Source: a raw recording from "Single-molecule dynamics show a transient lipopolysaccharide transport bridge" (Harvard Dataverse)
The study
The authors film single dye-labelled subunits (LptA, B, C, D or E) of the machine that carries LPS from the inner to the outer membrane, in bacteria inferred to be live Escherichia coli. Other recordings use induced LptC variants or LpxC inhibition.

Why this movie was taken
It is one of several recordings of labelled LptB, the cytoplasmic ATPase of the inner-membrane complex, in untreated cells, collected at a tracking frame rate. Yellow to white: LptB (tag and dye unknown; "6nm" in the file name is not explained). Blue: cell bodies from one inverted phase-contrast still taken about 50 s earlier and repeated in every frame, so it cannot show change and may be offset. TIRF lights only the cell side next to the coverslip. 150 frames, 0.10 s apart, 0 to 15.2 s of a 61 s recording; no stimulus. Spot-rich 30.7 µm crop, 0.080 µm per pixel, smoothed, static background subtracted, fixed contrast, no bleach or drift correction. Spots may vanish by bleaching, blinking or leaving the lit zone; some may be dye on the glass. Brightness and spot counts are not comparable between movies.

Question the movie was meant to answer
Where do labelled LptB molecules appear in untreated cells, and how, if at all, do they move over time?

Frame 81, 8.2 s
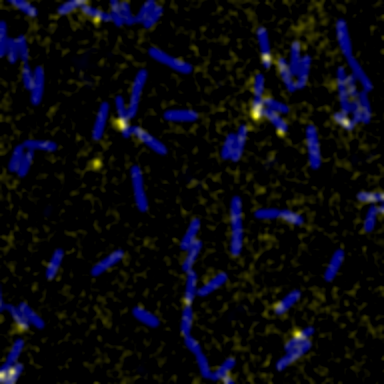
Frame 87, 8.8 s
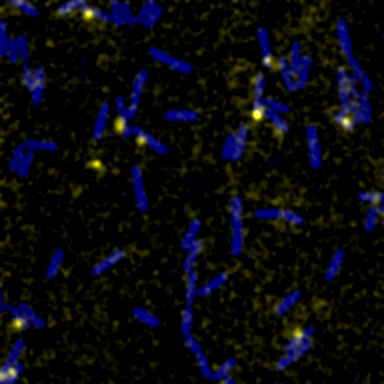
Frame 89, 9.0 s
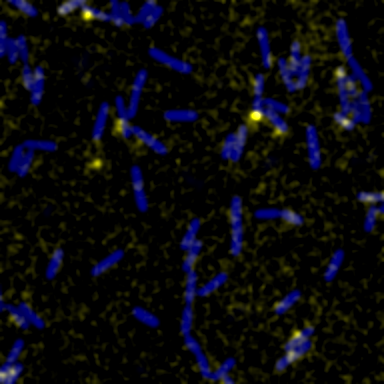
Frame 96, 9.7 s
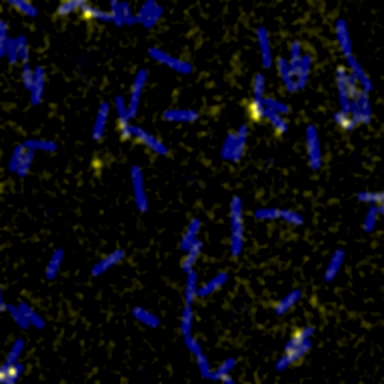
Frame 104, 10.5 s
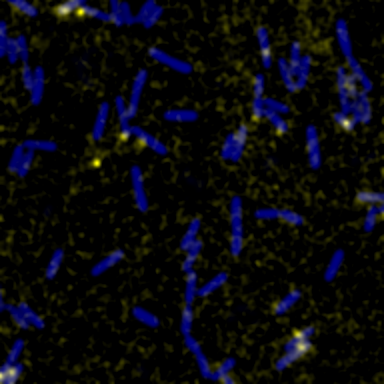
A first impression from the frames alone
Stop-and-go LptB: move, tight pause, move again. A bright compact LptB signal is nearly still to 8.3 s, slips about 0.8 µm by 8.8 s, holds to 10.2 s with scatter of about 0.03 µm (as small as the off-cell spot), then shifts about 0.6 µm by 10.5 s. It stays visible across the transitions, so a dark-gap swap is less likely than in most tracks. Reversible capture, perhaps LptC/LptA docking to an outer-membrane partner and releasing, would look like this (inference). It would put one hold in the range of seconds. A corral at the cell junction or two dyes trading brightness remain possible.

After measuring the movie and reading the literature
A transporter subunit glides, parks, then glides again
In one of 10 moving LptB tracks in this film, a labelled spot moved along a bacterium, stopped for about 1.5 seconds and moved on, as expected if the lipopolysaccharide pump is briefly caught and released, although the film cannot show what caught it.

LptB is the cytoplasmic motor of the machine that exports lipopolysaccharide. Its complex can dock, through LptC and LptA, onto LptD in the outer membrane. A docked complex should stop; an undocked one should wander. Nothing in these films shows the partner, so the tests that would name it (two colours, LptA or LptD depletion, ATPase-dead LptB) remain undone.

The reported track is real. One spot, one of 10 moving tracks in the movie, is visible in every frame from 75 to 107. It loiters loosely (82 nm scatter), slips about 0.8 µm, then holds for 1.5 s with 29 nm scatter, the same as an off-cell spot (26-39 nm), and then shifts about 0.6 µm in three frames. Still spots move 54 nm or less meanwhile. Two fixed dyes trading brightness fit the transition frames 2.4-6 times worse than one moving spot. Wandering at a single rate in the same box never gave such a hold in 3,000 simulations.

Could the processing have made it? Smoothing, one static background and a fixed contrast are the same in every frame, so they cannot move a spot; saturation affects up to 19 core pixels and was masked. The crop and 15 s excerpt limit how long holds can be followed. TIRF hides motion in depth.

With one fixed 1.3 s window, 12 of 30 moving LptB tracks over four movies contain a hold that a single rate does not explain; 13 do not. Complete move-hold-move is rarer: this track and two or three in movie 022. One candidate in 026 fails and 023 has none. My event classifier is prone to false positives in long tracks and misses many real holds, so I give no prevalence.

The controls weaken the bridge explanation. All LptD sites are still, but six of ten lie off the cells, probably dye on glass. On cells alone, 4 of 4 LptD and 17 of 36 LptB sites are still, P=0.11. LptC, which should behave like LptB, shows a significant hold in 1 of 10 moving tracks.

I therefore put reversible capture of this LptB at about 88%, and capture by the transport bridge at about 50%. A one-off obstacle in the envelope is the main rival.

The source paper could not be opened, but its title in the record announces a transient transport bridge from single-molecule dynamics. The nearest paper I opened describes TonB slowed by its outer-membrane partner; TOM in vitro shows the same stop-and-go shape. What remains is one attractive single-track illustration of an idea the source already states in its title.

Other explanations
1) One-off trap by peptidoglycan, a large envelope complex or the cell pole: about 25%. The hold site had no other detection within 0.24 um in the movie, which speaks against a permanent corral but not a transient obstacle. 
2) Transient sticking of the cell, label or envelope near glass: about 7%. The LptD movie shows dye does lie on glass (6 of 10 sites off-cell); LptB is cytoplasmic, so direct sticking is unlikely. 
3) Axial motion out of plane seen as a hold: about 5%. 
4) Single-rate confined wandering: P<1/3000; about 3%. The move-hold-move classifier alone gives 2-4% false positives in 35-frame tracks and up to 29% in 66-frame tracks at D 0.01-0.02 um2/s. 
5) Two dyes exchanging brightness: rejected in the transition frames; exchange between two moving molecules not wholly excluded, about 3%. For the other tracks this test was not run. 
6) Drift: excluded.

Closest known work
Nearest paper opened: PMC5147803 (passages), TonB in live E. coli, an inner-membrane protein whose motion is analysed as a mixture of free and FepA-bound; same idea, different protein, and inferred from MSD mixtures in the passages read. Left as new relative to it: the switch seen within one track, in the Lpt system. 
PMC10842706 (tried, not openable; title from record): same proteins and movies, transient bridge stated in the title. 
PMC9114391 (opened, passages): TOM-CC stop-and-go by reversible anchoring in an artificial membrane on hydrogel; same track shape, different protein, in vitro. 
PMC10794137 (opened, passages): LptB2FGC structure and bridge path; no such dynamics in passages read. 
PMC8727689 (only the header returned): title says Lpt complex stability depends on LPS. 
PMC12738788, PMC13742822 (opened): no passage matched the single-molecule terms.

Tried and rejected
Rejected: two-dye exchange, drift, free, 1D-confined and box-confined single rates, recurrent trap. 
Went against the reading: LptD as an outer-membrane control. The track-level contrast (30/63 v 14/14, P=0.0002) counted repeat tracks of one spot and glass dye; by unique site 24/54 v 10/10, P=0.001; on cells only 17/36 v 4/4, P=0.11. Six LptD sites lie 0.6-2.6 um from a cell (one on a check's deduplicated list per site), and no nearby mask offset rescues this: only a shift of about 2 um fits 9 or more tracks. Two-sided events LptB 5/63 v LptD 0/14, P=0.58. Candidate in 026 fails. LptC near-absence. Event counting as prevalence; classifier power is only 7-39%. 
Errors fixed: wrong off-cell coordinates (corrected in 17); crash on grey movies (rerun in 21).

